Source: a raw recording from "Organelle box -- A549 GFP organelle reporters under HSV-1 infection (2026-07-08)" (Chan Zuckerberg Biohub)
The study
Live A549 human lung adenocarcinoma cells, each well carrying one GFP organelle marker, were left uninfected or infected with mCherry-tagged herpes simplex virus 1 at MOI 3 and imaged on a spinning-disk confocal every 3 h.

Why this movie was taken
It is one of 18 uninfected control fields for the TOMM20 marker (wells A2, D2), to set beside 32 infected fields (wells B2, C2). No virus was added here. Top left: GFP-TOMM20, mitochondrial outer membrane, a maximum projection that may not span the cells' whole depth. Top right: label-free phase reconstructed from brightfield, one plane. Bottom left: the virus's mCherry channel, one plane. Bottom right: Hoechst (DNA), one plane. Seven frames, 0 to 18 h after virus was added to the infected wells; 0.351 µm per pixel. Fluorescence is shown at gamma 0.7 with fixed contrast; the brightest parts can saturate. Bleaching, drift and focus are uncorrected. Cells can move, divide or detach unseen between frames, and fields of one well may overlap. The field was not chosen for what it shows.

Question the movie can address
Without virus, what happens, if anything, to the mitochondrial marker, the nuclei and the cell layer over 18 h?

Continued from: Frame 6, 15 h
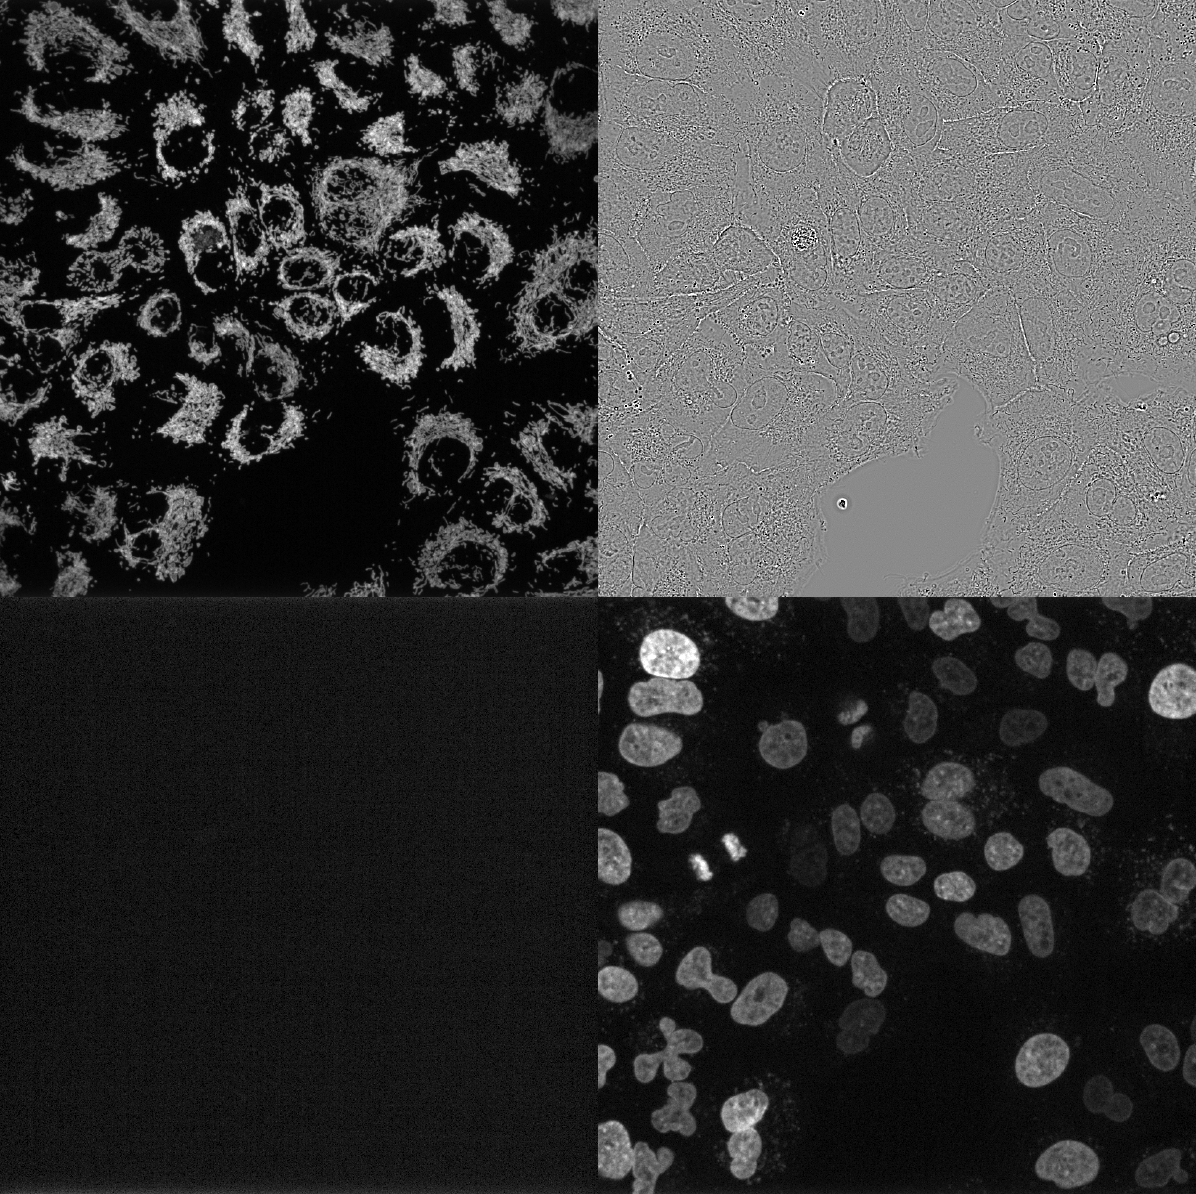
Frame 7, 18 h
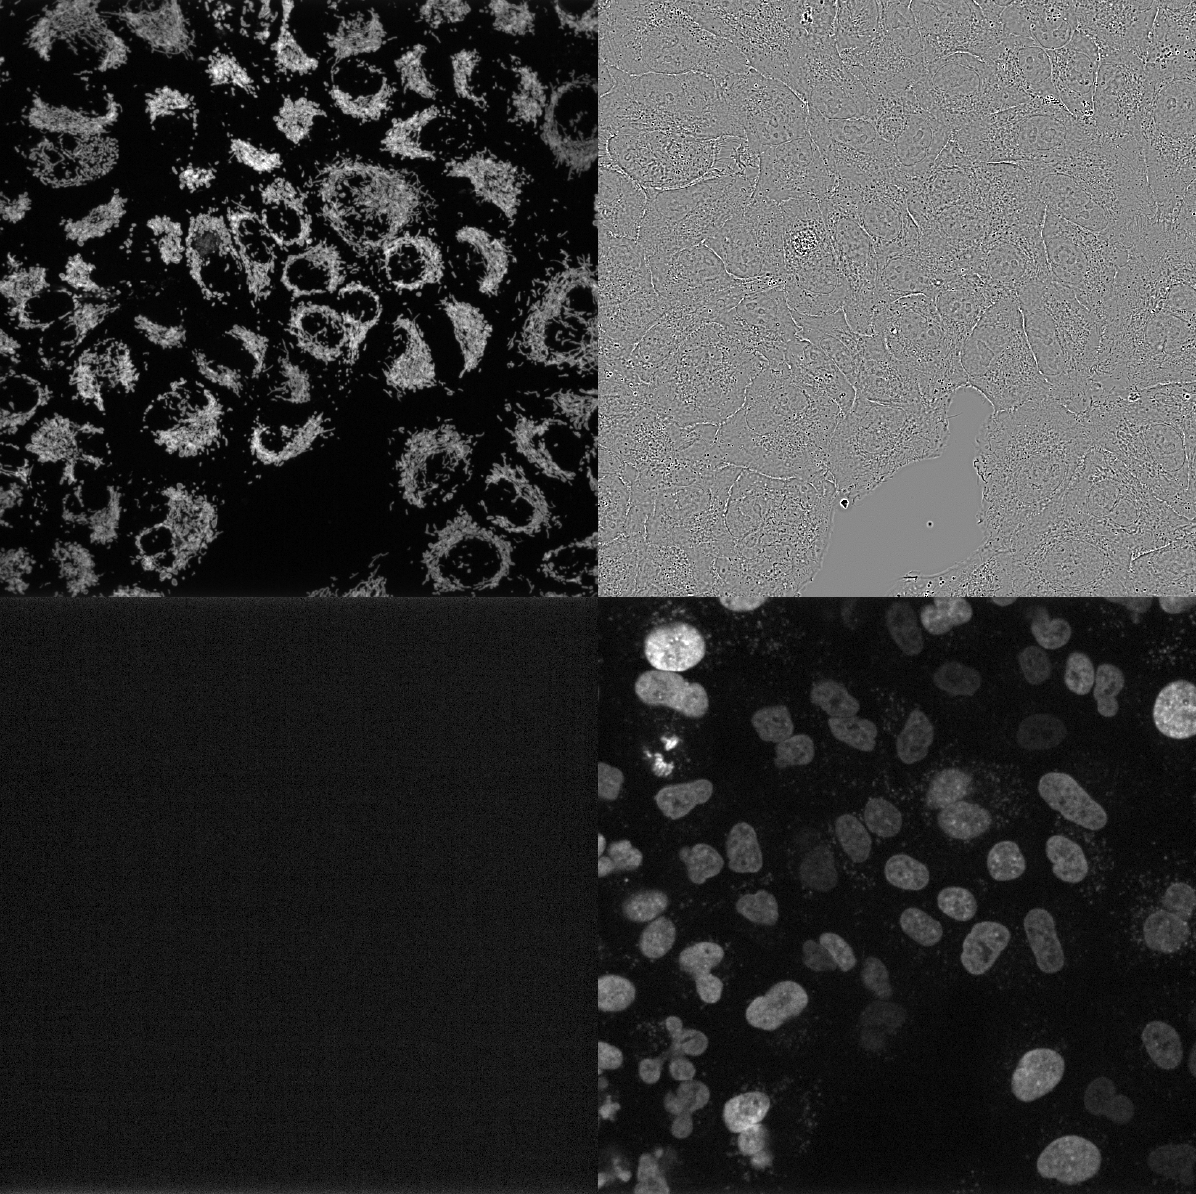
Uninfected cells are still completing mitosis at 18 h, and both divisions caught at 15 h have finished. The left-hand daughters now have decondensed nuclei, one oval and one lobed, and their loose TOMM20 networks have regathered into compact clumps. Near the top, the telophase pair has re-formed two nuclei; beside it, a single round nucleus has been replaced by two, with separate TOMM20 clumps where its ring was, so that cell probably divided too. At the lower left edge, a large smooth nucleus has given way to two small clumped chromatin masses about 22 µm apart, each near its own TOMM20 cluster, probably late telophase.

At upper left, a smooth nucleus has condensed into several disordered chromatin clumps, with TOMM20 spread as short pieces through a rounded-edged cell. This is probably prometaphase or a multipolar mitosis; the latter could generate the layer's lobed nuclei, but one plane cannot decide.

Spreading cells have sealed the smaller gap and further narrowed the larger. The multilobed, binucleate and vacuolated cells persist. Over 18 h, TOMM20 is rearranged and partitioned without lasting fragmentation. Its typical mitochondrial brightness has fallen by about a fifth while Hoechst fell more, which bleaching could explain. Division and irregular nuclei alone are not evidence of infection here.

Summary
Uninfected A549 cells keep cycling and migrating, and they rearrange their mitochondria as they do so. At 0 h most TOMM20 networks are perinuclear rings or crescents of threads and short rods, and an open gap interrupts the layer. In dividing cells the networks become loose short pieces shared between two chromatin masses, as at 6 h and 15 h. By 9 h and 18 h these divisions have produced decondensed nuclei, each with a regathered clump. A rounded metaphase cell appears at 9 h, and single nuclei are replaced by smaller pairs by 3 h and 12 h, though 3 h sampling makes some of these lineages inferences. One division probably failed: two lobed nuclei joined by a DNA strand at 0 h share one TOMM20 network from 3 h onward. Interphase networks also change: a migrating binucleate cell carries long threads at 6 h and a round network by 9 h. Edge cells spread and meet by 12 h, seal the smaller gap by 18 h and leave a reduced larger one; bare area falls from about 8,600 to 2,000 µm². Both the added cells and their spreading probably contribute. Many nuclei are lobed throughout.

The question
Without virus, TOMM20 is repeatedly reshaped and partitioned, but shows no collapse or lasting fragmentation. Median TOMM20 brightness within mitochondria falls 22% over 18 h, while its mean over the cell-covered area falls only 7%. Nuclear Hoechst falls 42%. Two other uninfected fields show TOMM20 falls of 19 and 24%, so bleaching is a likely contributor, though a real decline cannot be excluded. Cells divide throughout, irregular nuclei are present from 0 h and can form after mitosis (6 to 9 h), and the layer fills in (compare 0 and 18 h). The mCherry channel stays essentially empty. The movie clearly answers what this field does in outline, but only partly answers the control question, since it is one field. TOMM20 reports outer-membrane distribution, not respiration. Two infected fields lost 27 and 29% of TOMM20 brightness, close enough that brightness alone separates them poorly; their bare area grew, while it shrank here. Virus effects need comparison across wells, excluding mitotic cells.

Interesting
1. The granular body beside a small cell at 0 h appears to lie within that cell's outline by 6 h. From 9 h the cell holds a vacuole with diffuse GFP-channel signal and has a dim nucleus, yet it survives to 18 h. This could be engulfment of debris or a neighbour; confidence is low to moderate. Faster z-stacks with a LAMP1 or pH-sensitive marker would test it.

2. Large, Hoechst-bright nuclei at the upper left and right edge persist without visible division, with comparatively dim TOMM20 networks. They may be polyploid, slowly cycling or arrested cells; persistence is clear, the explanation uncertain. Cytokinesis failure like that suspected at 0 to 3 h is one route to extra DNA. FUCCI reporters, DNA-content measurement and full-depth TOMM20 quantification would help.

3. Fine Hoechst-channel specks outside nuclei rise gradually from 0 h, roughly doubling per cytoplasmic area by 18 h. Lysosomal dye, mitochondrial DNA, debris or mycoplasma are possible; confidence in the increase is moderate, in its cause low. Lysosomal and anti-DNA staining, mycoplasma PCR and unstained controls would separate these.

